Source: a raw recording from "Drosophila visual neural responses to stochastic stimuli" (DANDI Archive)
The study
The authors image neurons of the motion-detection circuit in the optic lobe of living fruit flies viewing visual stimuli. They alter ion channel expression in single cell types to ask how the timing of excitatory and inhibitory inputs relates to the speed tuning of the direction-selective cells T4 (light edges) and T5 (dark edges).

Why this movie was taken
It is one of many recordings collected to measure the responses of individual cell types with and without manipulation; it was not chosen for what it shows and may be uneventful. It shows Mi1 neurons, excitatory medulla inputs to T4, in a female fly with a dominant-negative Shaker potassium channel in Mi1. GCaMP6f brightens as calcium rises. One grey fluorescence panel, 0 to 59.69 s, 195 frames, each the average of 4 raw frames (about 0.31 s at the stated 13 Hz; the series header says 3 Hz, taken to be an error), so faster changes are blurred. The stimulus during the clip is not stored. Horizontal stripes or uniform flicker are probably stray stimulus light. Frames appear already motion-corrected, which can leave black margins and jumps; bleaching is uncorrected. Contrast is fixed, smoothing 1 px, scale unknown; the picture may be rotated or mirrored.

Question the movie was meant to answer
Does Mi1 calcium signal change over time during the visual session in this genotype, and if so where and how?

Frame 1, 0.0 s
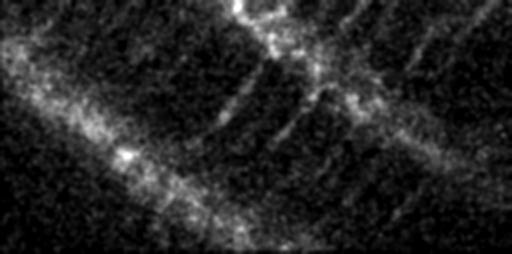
Mi1 neurons carry light-increment signals through the fly medulla, one cell per visual column. From other work, L1 releases inhibitory glutamate in the dark; light reduces that release, so Mi1 depolarises and its calcium rises, although Mi1 keeps these responses when it alone loses the glutamate-gated channel, so other synapses must contribute (PMC6845231). Its terminals then excite T4 dendrites in layer M10 with acetylcholine (PMC8891015). Mi1 normally signals with graded potentials and arborises in M1, M5 and M9/10. Two of those arbor layers appear here as oblique bands joined by thin axons. The smoother band lies on the far side of the axons and at most a faint process or two runs on beyond it, so it is probably M9/10, the output layer. The clumpier band has clear neurites on both sides and is probably M5. The faint processes keep both labels tentative.

Shaker channels pass a fast, inactivating potassium current. Their dominant-negative subunit should weaken it in Mi1, possibly changing the size or timing of depolarisation and so the excitation T4 receives. The clip tests whether calcium varies during viewing; without a control fly it cannot assign a cause.

At this moment GCaMP6f is detectable in both layers and fainter in the axons, with one compact, bright patch in the presumed M9/10 arbors. That patch may be a column with raised calcium, or simply denser arbor or stronger expression; a single frame cannot separate these.

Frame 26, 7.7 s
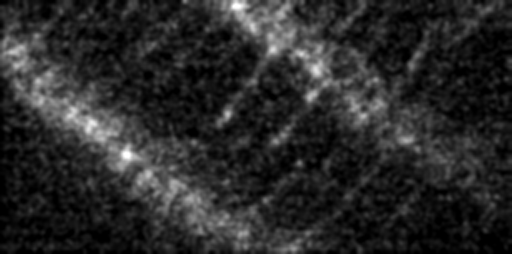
Mi1 calcium shows no clear, lasting change in either arbor layer over these 7.7 s. The compact patch in the presumed M9/10 layer stays bright throughout, which weakens the idea of a brief columnar response: GCaMP6f signals usually fade within about a second of calcium falling. Denser arbor or stronger expression in that column is now more likely, though sustained or repeatedly renewed calcium entry remains possible. The M5 clumps and the swellings along the axons also keep their places, as fixed varicosities would.

Small patches within the M9/10 band do brighten and dim from moment to moment, but without a consistent direction and no more than neighbouring frames flicker. Axon segments fade in and out similarly, probably from noise and slight focus shifts. If the fly was viewing a stochastic pattern, neighbouring columns could be driven at different times, giving small local responses rather than a layer-wide rise; averaging over 0.31 s would blunt them further. The steady picture therefore does not show that Mi1 is silent.

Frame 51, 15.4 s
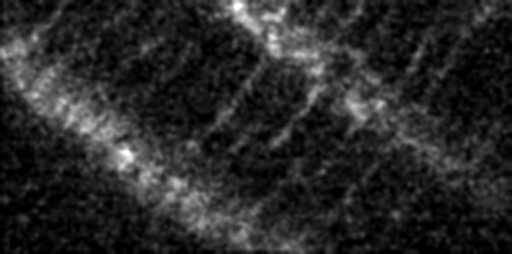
Mi1 again shows no lasting calcium rise or fall in either arbor layer between 7.7 and 15.4 s: the signal of each layer scatters by only about 1.5% from frame to frame around an unchanged level, so any visual drive is not building up into a layer-wide change. The compact patch in the presumed M9/10 arbors persists in the same column. It dips by about 10% for three frames around 8.9 s and is about 10% above its usual level at 10.2 s, then goes on flickering by similar amounts up to 15.4 s. A dense arbor or strong expression would explain why that column stays brightest.

The flicker itself is probably mostly the noise of collecting few photons per frame. A calcium change held by GCaMP6f should usually carry over from one 0.31 s frame to the next, whereas highs and lows here mostly reverse at once; the dip is the longest exception and is still no larger than chance allows across this many arbors. The thin axons gain and lose visible length out of step with the patch and with one another, which suits dim, fixed processes under the same noise better than a focus shift that would affect them together. Neighbouring M9/10 arbors also fluctuate without order, giving no sign of activity spreading from column to column. The M5 arbors keep their clumped layout.

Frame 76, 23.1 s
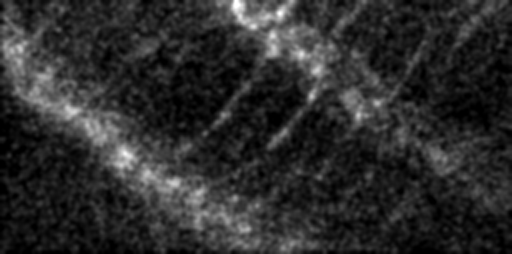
Mi1 arbors still show no sustained calcium change in either layer, so whatever input they receive between 15.4 and 23.1 s leaves their average signal within about 1% of where it was. The compact patch stays in the same column and flickers by about 5%, with no trend, which adds to the case for a dense or strongly expressing arbor. A small spot near one end of the layer stands out at 16.6 s only; a brief local calcium rise is possible, but one averaged frame cannot separate it from noise.

The presumed M5 arbors keep their architecture. Their neurites outline a rounded, darker space, easy to see at 23.1 s, but the contrast between its rim and its interior is the same as at the start of the recording, so the loop neither forms nor opens here. Further along M5, fainter rims surround other dark spaces at similar intervals. These are probably fixed Mi1 branches arranged around unlabelled neurites that share the medulla columns. An axon next to the loop also looks more continuous by 23.1 s, most likely because a dim, fixed process happened to yield more photons in that frame, not because of calcium entry or growth within seconds.

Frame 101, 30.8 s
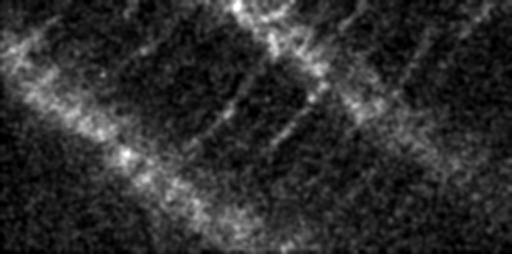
Mi1 calcium again holds near its earlier level in both arbor layers, with no layer-wide rise, fall or spread between columns from 23.1 to 30.8 s. If visual input is reaching these cells, any responses are too brief, too small or too poorly synchronised to shift the layer's average at this sampling.

The one candidate for a local response is in the presumed M9/10 layer, where a clump a short way along from the persistent patch is about 20% brighter at 28.9 s, stays about 15% brighter to 29.5 s and is back at its usual level by 29.8 s. Rising within a frame and lasting almost a second would suit brief calcium entry into one terminal, but the change is only about twice the frame-to-frame noise and could arise by chance among so many arbors. Its neighbours do not follow in sequence.

At one end of the same layer, a neurite entering the arbors is seen more clearly in some frames than others, always along one path; its signal shows no rise beyond noise, so it is probably a fixed, dim Mi1 axon. The M5 loop persists unchanged, as fixed branches would. The compact M9/10 patch also keeps its column, with flicker of about 5%.

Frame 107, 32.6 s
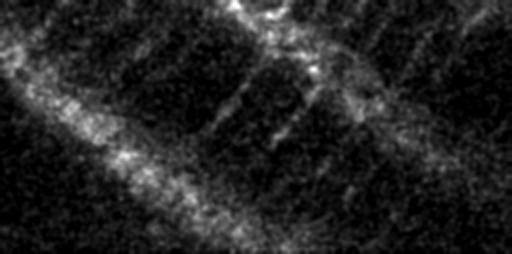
Mi1 output arbors stay near their earlier level here, with one modest local fluctuation: the compact patch in the presumed M9/10 layer is about 4% above its average at 31.1 s and 5 to 10% below it from 32.3 to 32.6 s. The neighbouring clumps, probably arbors of adjacent columns, show no matching decline and no sequential brightening, so nothing suggests activity passing along the layer.

A fall over about a second would fit calcium being cleared from a single terminal and GCaMP6f releasing it. However, the fall is less than two frames' worth of the scatter this patch shows throughout, so photon noise explains it without any calcium change. One axon loses its stretch nearest M9/10 by 32.6 s while short pieces of other axons appear, as expected when dim, fixed processes are sampled with few photons. The background between them is darker at 32.6 s, probably because less stray stimulus light reaches the detector.

The M5 loop and clumps persist. Any Shaker-dependent change in response timing cannot be judged from this fluctuation, because the light input to that column is unknown.

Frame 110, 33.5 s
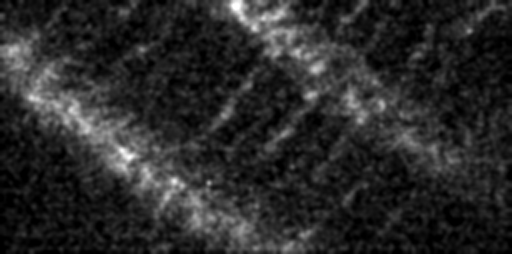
Mi1 calcium stays near its earlier level in both arbor layers over this second. The compact patch in the presumed M9/10 layer goes from about 9% below its average at 32.9 s to its average by 33.5 s, a change within its usual frame-to-frame scatter, so it gives no good evidence of renewed calcium entry into that terminal. At 32.9 s, several processes are easier to follow: one axon can be traced from M5 almost into M9/10, and a neurite at the far end of M9/10 is brighter than usual for that one frame, as are others beyond M5. Most are weaker or broken again by 33.5 s. Real calcium signals would not be expected to appear in separate thin stretches and vanish within 0.3 s, so this is probably chance in how many photons each dim process yields.

The briefly continuous axon bends as it nears M9/10, supporting the view that these fragments are fixed Mi1 axons linking the two layers. Small clumps rearrange elsewhere in M9/10 without ordered spread, so no columnar response can be identified.

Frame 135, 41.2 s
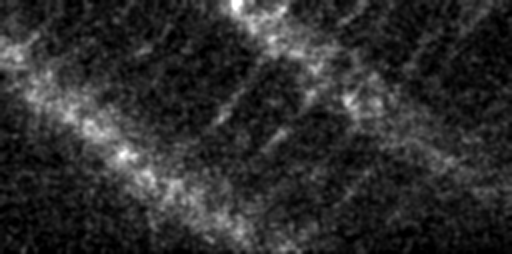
Mi1 calcium again shows no sustained change in either arbor layer between 33.5 and 41.2 s, so about 40 s of recording has revealed no build-up, and at most a decline of a few percent in M5. The compact patch in the presumed M9/10 layer is about 11% dimmer in the single frame at 34.8 s, then fluctuates around its usual level.

Its neighbours do not follow it. The next clump stands out at 36.0 s, while a short, slanted branch farther along shows at 33.5 and 34.8 s, fades at 36.0 and 37.5 s, and returns at 38.8 and 40.0 s in the same orientation. Independent calcium entry in separate columns could produce this mismatch, but the branch's unchanged form favours a fixed neurite, and brightness changes that do not carry over from one frame to the next suggest photon noise.

In M5, one small spot peaks at 40.0 s and is dimmer by 41.2 s. This could be a brief calcium rise in one arbor, but the spot was also prominent at 36.0 and 38.8 s, as a dense, fixed arbor would be, and no matching M9/10 response can be identified.

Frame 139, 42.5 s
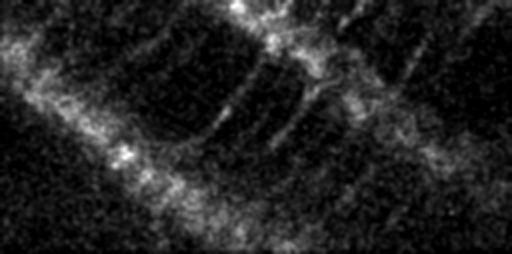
Mi1 calcium stays near its earlier level in both the output and the M5 layers, and what changes is mostly how clearly the fixed axons between them stand out. At 42.5 s one axon can be followed from M5 through a small swelling and bends toward M9/10, along the same curved course seen at 32.9 s. Its neighbour, broken at 41.2 s, looks joined up from 41.5 s and shows a fork where it meets M5, probably a side branch feeding that layer's arbor. The axons themselves are no more than about one noise step brighter. The neuropil between them is unusually dark in this frame, probably because less stray stimulus light reached the detector, so dim processes gain contrast without any calcium entering them.

The M5 loop is open at 41.5 s and looks more like a compact clump at 42.2 s, with faint clumps farther along M5 at 42.5 s. Its changes do not carry over between frames, so photon noise over fixed branches is more likely than local calcium entry. The M9/10 patch keeps its column.

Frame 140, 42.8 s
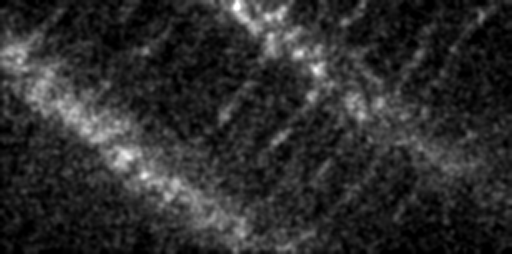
Mi1 axons appear to lose continuity, while calcium in both arbor layers stays near its earlier level. Within 0.3 s the axon that curved into M9/10 is reduced to a short piece around its swelling, and its neighbour's fork at M5 drops out, leaving a spot near the branch point and a segment farther down the axon. Other neurites beyond M5 become easier to trace in the same frame. The background between the axons rises more than threefold at this moment, probably because stray stimulus light has returned after a dark frame; that glow and the usual photon noise would hide dim, fixed processes. The signal in the axons falls by only one or two noise steps, so there is no sign of calcium leaving some cells and entering others, which would in any case be fast for GCaMP6f.

The M5 clump beside the fork separates into two compact spots, and fainter clumps farther along that layer soften. Brief calcium entry into single arbors could contribute, but one averaged frame cannot show it. The M9/10 patch is slightly softer in its usual column.

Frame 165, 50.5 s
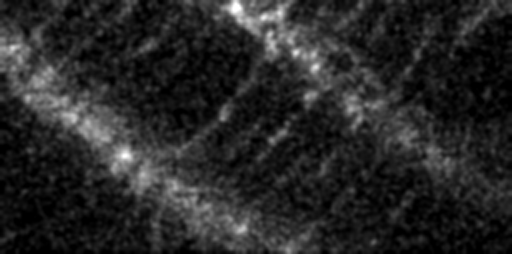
Mi1 calcium shows no sustained change in either arbor layer from 42.8 to 50.5 s, so any visual responses still leave no slow trace in the layer average; the M5 arbors are only about 2% below their average for the recording so far. The compact M9/10 patch stays in its column: it shows two bright points at 48.0 s, broadens at 49.2 s and is compact again at 50.5 s, while its total signal at those times stays within a few percent of its average. The adjacent clump looks modestly brighter at 49.2 s, but its measured signal is also average, so no calcium entry into that terminal is indicated.

The curved axon is near-continuous at 46.8, 48.0 and 50.5 s and weaker at 49.2 s. Its recurring path and swelling fit a fixed Mi1 axon whose dim stretches rise above the noise in some frames and not in others. It meets M9/10 beside the bright patch and may supply that column or its neighbour. A faint thread runs on beyond M9/10 at 50.5 s; it is close to noise in one frame, but it lies where a weak process has been present all along, which makes the M9/10 label less secure.

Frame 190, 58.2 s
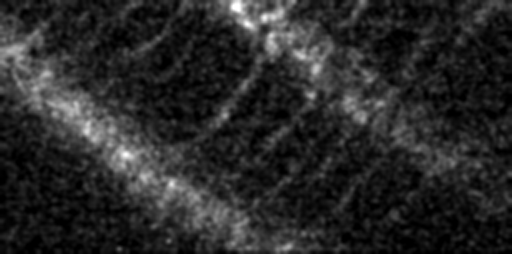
Mi1 calcium still shows no lasting change in either arbor layer from 50.5 to 58.2 s, but the presumed M9/10 arbors look more columnar in one frame. At 54.2 s the persistent patch and its next two neighbours stand out as three spaced, compact clumps, probably terminals of adjacent columns; they are about 10 to 20% above their usual level. A shared light increment could raise calcium in all three terminals at once, and three neighbours brightening together is more than noise usually gives. By 54.5 s, however, the increase has gone and the middle clump is below average. GCaMP signals decay at roughly 1 to 5 per second in vitro at 20 °C (PMC5138832), so part of a real transient should still have been visible 0.3 s later; chance is at least as likely. M5 shows no clear matching event.

The curved axon remains on its usual path, weak nearest the clumps at 54.2 s, traceable by 55.7 s and a long, smooth arc at 58.2 s.

A thin process leaves the far side of M9/10 at 54.2 s and more clearly at 56.9 s, where a weak process has been present throughout. A layer with processes running beyond it may not be the deepest Mi1 arbor: the process may belong to another labelled cell, or the layers may be M1 and M5.

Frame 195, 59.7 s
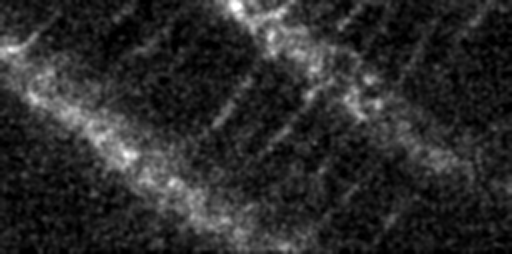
Mi1 calcium ends the clip near its earlier level in both arbor layers, with no layer-wide rise, fall or ordered spread between columns over the last 1.5 s. The persistent patch in the presumed M9/10 layer is about 20% dimmer for the single frame at 58.8 s and normal again by 59.1 s, too brief a dip to read as calcium. At that layer's end, the entering neurite is sharp at 58.8 s, weaker at 59.1 s and bright at its base by 59.7 s; it has faded and returned along the same path before, and a dim, fixed process under photon noise would do the same. So would the curved axon, whose long arc shortens, partly recovers at 59.4 s and shortens again while its neighbour becomes easier to follow.

Over the minute, Mi1 calcium is nearly flat: the signal fell by about 1% in M9/10 and 4% in M5 between the first and last 20 s, as slow bleaching or a slight drift would produce. In two control flies and two other flies with this same genotype, Mi1 arbors instead brighten and dim together by more than twofold over seconds. The genotype alone therefore does not abolish such signals. Here the stimulus may not have driven these columns, or the cells may have been unresponsive; the stimulus record would be needed to tell.

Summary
Mi1 neurons carry light-increment signals, one cell per visual column. From other work, light relieves L1's glutamatergic inhibition, with other synapses contributing (PMC6845231); Mi1 depolarises, calcium rises, and acetylcholine release excites T4 dendrites in M10. Dominant-negative Shaker should weaken a fast potassium current and could change the size or timing of this signal.

Two arbor layers joined by thin axons, probably M5 and M9/10, kept their arrangement from 0 to 59.7 s, and their GCaMP6f level was nearly flat, varying by about 2% around a slow decline of 1% in M9/10 and 4% in M5. One compact M9/10 patch stayed brightest in its column and flickered by about 6%. Axons that seemed to break and rejoin, as at 42.5 and 42.8 s, were probably fixed: their visible length varied just as dim, unchanging processes would under photon noise, and stray stimulus light changed how well they stood out. A slow drift of a pixel or less was the only movement found. Two brief M9/10 brightenings stood out slightly, in one clump from 28.9 to 29.5 s and in three neighbouring clumps at 54.2 s; neither is clearly more than chance.

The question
The movie answers this for slow and layer-wide changes: Mi1 calcium signal shows no sustained rise, no clear decline beyond what bleaching or drift would give, and no ordered spread in either layer. The two layers also do not fluctuate together. In most M9/10 and M5 clumps a single transient of about 35% lasting around a second would have been detectable; smaller or faster ones, or responses hidden by averaging, would not.

This flatness is unusual for the dataset. In two control flies and two other dominant-negative Shaker flies, arbor signal ranged more than twofold within a minute, against about 6% here. The manipulation alone therefore does not silence Mi1. Stray light flickered throughout, so the display was probably running, but whether it stimulated these columns is unknown. A poorly driven field of view, a weak stimulus or unresponsive cells are all possible. One clip per fly and no stimulus record cannot show a Shaker effect.

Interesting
Mi1 arbors here stay flat while those of two flies of the same genotype swing strongly. The most useful check is the stimulus log together with a full-field flash at the start of the session: a flash response would mean the clip's stimulus was ineffective for these columns, and none would point to unresponsive cells. I am confident the signal is flat, but not why.

One M9/10 column stays brightest throughout. Denser arbor or stronger expression is more likely than sustained calcium (moderate confidence). A calcium-insensitive red marker in Mi1, imaged with GCaMP6f, would separate these.

M5 neurites outline a rounded, darker space that is present at the same contrast from start to end, with fainter ones farther along the layer. Mi1 branches may wrap unlabelled partners in each column. I am confident the branches are fixed, but unsure what they enclose. A z-stack with a general neuropil stain, compared with connectome reconstructions, would test this.

A thin process leaves the far side of the presumed M9/10 layer. It is faint in single frames but present throughout. It could belong to another labelled cell type, or the two layers could be M1 and M5, which would change whether this patch is output to T4. The process is real with high confidence; its identity is open. A deeper z-stack with layer markers, or sparse single-cell labelling, would settle it.

